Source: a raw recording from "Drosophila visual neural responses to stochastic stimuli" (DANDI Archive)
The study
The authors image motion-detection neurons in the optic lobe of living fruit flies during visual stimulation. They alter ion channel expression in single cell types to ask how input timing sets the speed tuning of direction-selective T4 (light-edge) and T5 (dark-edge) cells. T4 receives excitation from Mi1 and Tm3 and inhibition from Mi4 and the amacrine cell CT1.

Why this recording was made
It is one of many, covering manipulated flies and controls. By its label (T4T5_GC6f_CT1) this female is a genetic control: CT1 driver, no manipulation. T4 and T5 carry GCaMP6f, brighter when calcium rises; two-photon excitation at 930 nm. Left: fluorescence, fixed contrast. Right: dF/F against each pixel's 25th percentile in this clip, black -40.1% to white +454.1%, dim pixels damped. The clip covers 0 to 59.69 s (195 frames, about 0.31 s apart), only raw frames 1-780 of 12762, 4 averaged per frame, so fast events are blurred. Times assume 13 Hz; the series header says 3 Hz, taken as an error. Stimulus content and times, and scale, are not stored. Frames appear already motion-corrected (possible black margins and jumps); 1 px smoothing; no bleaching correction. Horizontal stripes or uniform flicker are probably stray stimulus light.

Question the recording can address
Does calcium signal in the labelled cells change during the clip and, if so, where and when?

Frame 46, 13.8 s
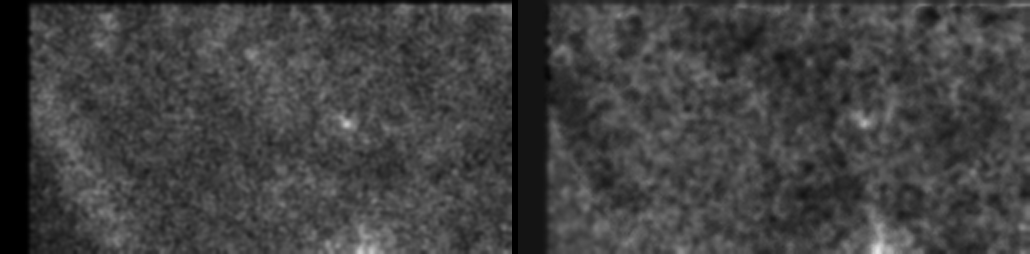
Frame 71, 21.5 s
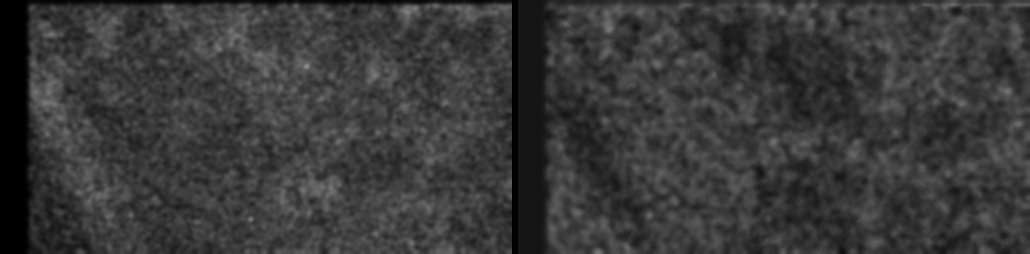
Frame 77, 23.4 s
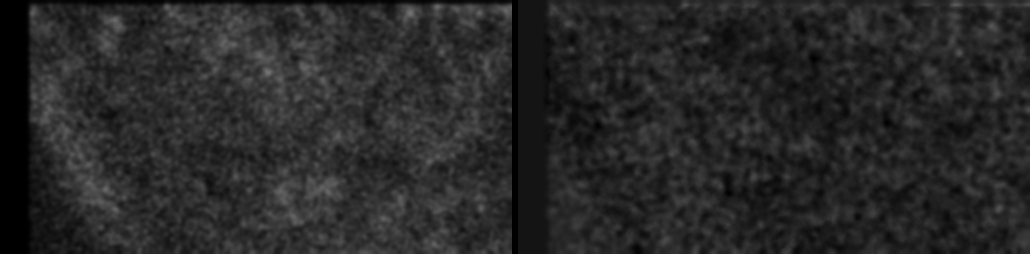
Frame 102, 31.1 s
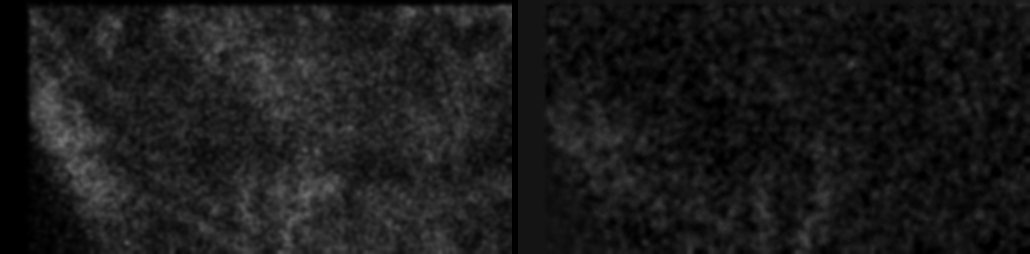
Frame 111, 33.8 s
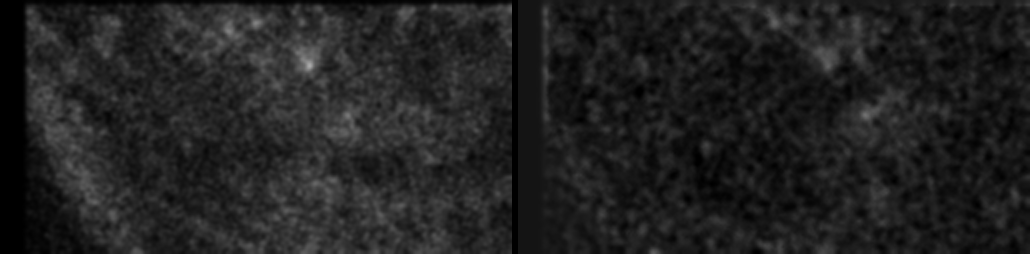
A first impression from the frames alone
One small site appears at the far end of the wave path in both directions and with both light polarities. The notes treat this spot as several events. A punctum lights at 13.8 s just after the forward bright wave, a small branched signal appears in nearly the same place at 33.8 s just before the reversed bright wave, and a punctum appears there again at 46.2 s just ahead of the reversed dark wave. Last in one direction and first in the other fits a retinotopic column beyond the lower arbors. A T4 or T5 terminal should prefer one polarity and one direction, so a site active in all three cases is unexpected. It may hold unresolved neighbouring T4 and T5 terminals of different subtypes, which is inference. The shape at 33.8 s is less compact, so identity with the other two events is probable, not certain. It showed no clear response in the forward dark wave.

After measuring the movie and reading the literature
Flickering spot not tied to all three waves
One tiny spot in the fly's motion-detecting tissue really does flash repeatedly, but one of the three reported flashes is probably a different nearby structure and most of the spot's active time falls in steady light, so it is not shown to answer both directions and both light polarities.

What the claim needs first: repeated, logged edges and T4-only or T5-only labels. None is available in this clip, in which each edge passed once, so polarity and direction tuning are untested. What can be tested went mostly against the claim.

Seen: a compact spot near (347,125) lights strongly at frames 46 and 151, at one place to about a raw pixel, and no grid ROI was stronger at those frames. So 2 of the 3 named events hold. The third, at frame 111, peaks 10-12 px away and precedes a separate branched signal in frame 112. Localisation error would move a punctum that far in 0-4.3% of quiet frames. A full-size flash at the spot during frames 111-113 would have been seen; a half-size one might not at 113, and an unfiltered ROI does rise about 2.5 SD at frame 112. The reversed light wave is therefore not supported, rather than strictly excluded.

The timing is looser than reported. The first 'flash' is a broken burst over frames 46-60, after stray light has levelled off, and there are unlisted flashes at frame 3 and frames 127-129. By luminance windows the spot is active in 1 of 4 edge passes: light 1 0/15 frames, dark 1 0/14, light 2 0/20, dark 2 2/16; also steady bright 15/50 and steady dark 1/80. Those frames form only about four bursts, so this shows that edges are not required; it does not prove that steady bright light drives the spot, although the second bright period is also slightly raised. In the claim's favour, the two strongest bursts start near opposite wave ends: the shift probability is 0.02 for those two, chosen after the fact, and 0.20 for at least two of all four onsets.

The first steady-bright plus second dark-edge pattern was found at 0/16 and 0/34 sites in the two CT1 controls and 7/37 in an Mi1 control. Steady-light activity itself is common: 17/27 sites here and 8/16, 10/34 and 32/37 elsewhere; the last is inflated, since 7/37 appear in sign-flipped data.

I therefore favour irregular activity of one small labelled process, spontaneous or brightness-related (about 0.6, inferred). Unresolved neighbouring T4 and T5 terminals remain possible (about 0.22). They would be ordinary: both types share layers and published pipelines discard weakly selective pixels or label ROIs T4- or T5-dominant. One cell ignoring polarity and direction is unlikely. Averaging four frames cannot invent the spot but could merge neighbours.

The nearest paper opened is PMC8769539; what is left as new is one site's irregular timing in one clip. The source paper could not be opened, so whether it shows this is unknown; the record does not.

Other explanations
1) Unresolved neighbouring T4 and T5 terminals at one retinotopic position. For: bursts 46 and 151 fall at the end of one wave and the start of the opposite one; 151 coincides with first dimming; T4 and T5 share lobula plate layers; sites active in both a light and a dark edge occur in all four movies (7/27, 2/16, 14/34, 22/37; stricter z 8: 4, 2, 11, 16). Against: burst 46-60 is long and follows the luminance plateau; frames 3 and 127-129 are not at edges; one trial. About 0.22.

2) Purely brightness-driven site (a sub-reading of the main explanation, stated separately if it is taken to explain every burst). For: 15 of 18 active frames are in steady bright, 26% of the clip, and the second bright period has a mean excess of 1.6 z over dark, top 1.6% of grid positions. Against: the second bright period is far weaker than the first, frame 3 is in the dark, and the brightest flash is at dimming. About 0.12.

3) One cell insensitive to polarity and direction. Against: 0/14 frames in forward dark, 0/20 in reversed light, and no punctum-sized signal there. About 0.03.

4) Noise, stray light or motion. Against: repeated place, z 12-13, sign-flip tail 3.5, small drift. About 0.03.

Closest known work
Nearest: PMC8769539 (passages read): GCaMP6f in T4/T5 axon terminals with moving ON and OFF edges; pixels with contrast-selectivity index below 0.2 are excluded 'to obtain clean T4 or T5 responses'. Same: preparation type and edge stimuli, and the implication that mixed pixels exist. Differs: repeated, logged stimuli; no flickering site in the passages read. Left as new: only this one site's irregular timing in one clip.

PMC10522332 (passages read): ROIs classed 'T4-dominant or T5-dominant' by light against dark edges. Same: both types imaged together. Differs: nothing on such bursts in the passages read.

PMC7069908 (review, passages read): T4 prefers ON, T5 OFF, with little response to the other; both end in joint lobula plate layers.

PMC5047565 (passages read): response regions for different directions overlap. Differs: gratings, region level.

PMC8371135 (passages read): T5 inputs carry ON information; T5 shows no significant negative calcium response to ON bars.

PMC5737883 (passages read): reverse-phi; no matching site in the passages read.

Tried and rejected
- ROI-minus-ring z against a field grid: supports frames 46-60 and 151-152; no signal at 111-113.
- Drift and noise: rejected.
- Missed response at 111-113 because bright neighbours suppress the filter: full size excluded, half size marginal at 113. A plain unfiltered ROI rises modestly at 112 (168 against quiet mean 57, SD 44), about 2.5 SD, against 504 and 578 at frames 46 and 151; this runs against complete silence.
- Displacement of frame 111 as localisation error: 0-4.3%. Frame 53 is a punctum-burst outlier at x 354, z 8.7.
- Circular-shift timing: 0.02 post hoc, 0.20 for four onsets.
- Site counts in other flies, then repeated with stricter steady windows, a z 8 cut and sign-flipped data. The Mi1 movie is inflated.
- My first report's '1/27' was wrongly set beside the punctum; it is another site.
- Averaging or excerpting: averaging 4 raw frames (0.31 s) and display smoothing cannot create a repeated spot, but blur onset order and could merge brief flashes or neighbouring terminals. The clip is 780 of 12762 frames, so one pass per edge makes chance coincidence likely. The stored motion correction cannot be audited.

